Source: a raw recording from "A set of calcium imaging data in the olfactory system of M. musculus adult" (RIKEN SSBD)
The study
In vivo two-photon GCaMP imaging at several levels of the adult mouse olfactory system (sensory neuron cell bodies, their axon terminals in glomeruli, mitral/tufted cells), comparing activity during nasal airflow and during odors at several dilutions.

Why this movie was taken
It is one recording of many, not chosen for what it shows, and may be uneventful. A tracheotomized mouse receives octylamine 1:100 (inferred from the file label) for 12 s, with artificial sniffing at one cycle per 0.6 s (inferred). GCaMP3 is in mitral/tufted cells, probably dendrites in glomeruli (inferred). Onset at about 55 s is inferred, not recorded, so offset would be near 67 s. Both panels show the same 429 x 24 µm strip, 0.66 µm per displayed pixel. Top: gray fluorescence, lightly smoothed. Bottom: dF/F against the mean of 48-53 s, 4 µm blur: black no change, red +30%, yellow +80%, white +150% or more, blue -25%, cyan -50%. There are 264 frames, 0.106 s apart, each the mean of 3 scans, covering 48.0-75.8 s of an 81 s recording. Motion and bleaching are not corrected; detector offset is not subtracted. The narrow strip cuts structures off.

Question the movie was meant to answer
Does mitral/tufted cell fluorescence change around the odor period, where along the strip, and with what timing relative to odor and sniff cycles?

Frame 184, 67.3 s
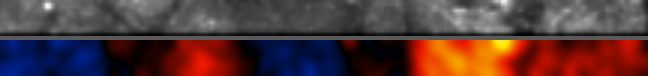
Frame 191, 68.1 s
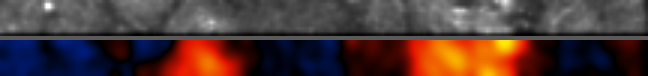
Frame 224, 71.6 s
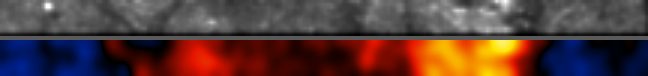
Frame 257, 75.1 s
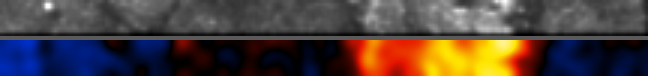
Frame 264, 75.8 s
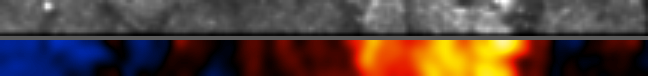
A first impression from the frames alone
A glomerulus stays highly active after the odor while its sniff rhythm nearly vanishes, then returns in opposite phase. Seen: these tufts stay about 50-75% above baseline to the end, although the rightmost glomerulus is at baseline by about 68 s. Measured in the notes: their pulses fall from about 12% to about 2% either side of the mean, then return weakly, highest when the far left is lowest. Before odor they barely followed airflow. Established: GCaMP3 decays in well under several seconds, so indicator lag cannot hold this level. Inference: a phasic, odor-carried drive gives way to a tonic one, such as recurrent tuft excitation or odor held in mucus. The returning opposite-phase rhythm may then be inhibition paced by neighboring airflow-driven glomeruli, cutting into that plateau.

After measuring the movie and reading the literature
Glomerulus stays active after odor, loses sniff rhythm
In 4 of 4 trials at one site in a mouse's olfactory bulb, one glomerulus stayed strongly active for at least eight seconds after the inferred end of an odor, while its pulsing with each artificial sniff shrank about five-fold and then returned only faintly, out of step with the airflow rhythm.

What sustains the activity described here was not tested and cannot be from these files. There is no sensory-terminal recording, odor monitor, blank trial or second pump rate for this field, and stimulus times are inferred.

During the odor the tufts left of the dark gap rise and fall with each artificial sniff. When it ends, the bright glomerulus on the far right falls to baseline in one to two seconds. The tufts hold or dip, then climb, from +65% late in the odor to +89% at 72-76 s. This happens in 4 of 4 trials, all from one field and one odor label, so it describes one glomerulus and not a class.

In the same 4 of 4 trials their pulsing falls from 14-16% to about 3% of baseline. Airflow did not stop: four other regions keep the 1.667 Hz rhythm in the same frames. An indicator ceiling is unlikely, since peaks during odor were about as high as the plateau while the swing stayed large, though the plateau mean is somewhat higher. Averaging three scans costs only 5% of a rhythm at this rate, saturated pixels are at most 0.04% and lateral motion at the sniff rate is at most 0.04 pixel. Axial motion was not measured.

The returning rhythm is the weakest part. It is more than 90 degrees from the far-left rhythm in 4 of 4 trials but close to exact opposition in only 2 of 4, and clears all noise alone in 2 of 4. Pooled it is real, 2.8% at about -150 degrees, but absent before about 71 s. A stronger reversal lies at 122-148 um, where the phase flips during the odor and stays flipped in 4 of 4 trials.

My reading, at 45%, is a tonic sensory source such as odor held in mucus, helped by release from inhibition: the patch at 243-266 um, silent during odor, ramps up over the same seconds. Against it, residual odor should decline while these signals rise. A self-sustaining bulb circuit is almost as likely, at 35%. The late phase fits airflow-paced inhibition or a long delay equally well.

The ingredients are known. Mouse mitral/tufted glomeruli carry odor information for ten seconds or more after offset (PMC13066794), and their glutamate drive can be tonic rather than respiratory (PMC8059884). Phase shifts against an airflow rhythm belong to the likely source, Iwata 2017, seen only in summary. What I did not find in print is one glomerulus changing from sniff-locked to sustained at offset with its mean preserved.

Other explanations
1. Circuit-held persistence (recurrent tuft excitation, mGluR1, persistent mitral discharge, disinhibition): about 35%. For: F and E rise after offset, when input should fall. Against: nothing here separates it from sensory drive.
2. Odor still reaching the nose after 67 s: about 12%. For: no odor monitor; an amine may stick to tubing; B in trial 11 shows a brief bump at 67.5 s (+28%). Against: G and A fall within 1-2 s, and airborne odor should still pulse with sniffs, unless F is saturated on the sensory side.
3. Indicator ceiling: about 4%. For: the plateau mean is somewhat above the late-odor mean. Against: similar peaks with a large swing during odor; G reaches +150%.
4. Motion, focus, display or averaging artefact: about 3%. Against; neighbors change in different directions at once. Axial motion and tracheal-breathing motion were not measured.
5. For the late phase only, a delayed excitation rather than inhibition: about 40%; one pump rate cannot separate delay from inversion.
6. For the late phase only, out-of-focus light or noise: about 15%. Against: E and G next to it have a different phase (-4, +51 deg pooled), and it survives pooling; but only 2 of 4 trials clear noise alone.

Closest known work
Nearest: PMC13066794 (opened, passages). Same: mouse mitral/tufted glomeruli stay informative about odor for 10 s or more after offset, and some start only after offset. Differs: ON and OFF ensembles are nearly exclusive, whereas F is active in both; no sniff-cycle analysis in the passages I read.
PMC8059884 (opened, passages): tonic, non-respiratory glutamate drive and slow returns after offset. Differs: phasic or tonic by odor or glomerulus; I saw no switch at offset.
PMC6597857 (opened, passages): mitral excitation outlasting sensory input, often over 4 s, under artificial inhalation. Differs: single inhalations.
PMC4219419 (opened, passages): 15 s odors; slow and off responses in mitral but not tufted cells. Differs: no sniff phase.
PMC3610170 (opened, passages): apparent offset responses due to sniff bursts. Differs: sniffing is fixed here.
PMC5179112 (opened, passages): respiratory inhibition gating mitral cells; a lead for the phase only.
PMC6056506 (opened, passages): very sensitive amine receptors; no offset kinetics found.
PMC12506969 (opened, passages): summarizes Iwata 2017.
Not opened: Patterson 2013 (PMC3761593, not in the collection) and Matsumoto 2009; titles only.
Left as new: one glomerulus going from sniff-locked to sustained at offset with its mean preserved, and the weak late phase change.

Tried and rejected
Indicator or pixel ceiling: largely rejected.
Lateral motion, duplicated frames: rejected.
Pump stopping: rejected, A, C, D, G stay rhythmic.
Other structures lit in the plateau: rejected, map correlation 0.95-0.97.
Parts of F cancelling by different phases: rejected; across-strip thirds and top-to-bottom thirds agree.
Three-scan averaging hiding the rhythm: rejected, gain 0.95 at 1.667 Hz, 5.7 samples per cycle.
Detrending choice making the late phase: rejected, orders 3, 6, 8 and six windows agree except 69.6-72.7 s, where nothing is detectable.
E and F as one optical signal: not supported, fast residuals correlate 0.08-0.39 against 0.75-0.81 within F.
My earlier statement that B switches off within a second: withdrawn, B shows an offset bump in trial 11.
Two literature searches did not run, allowance spent.

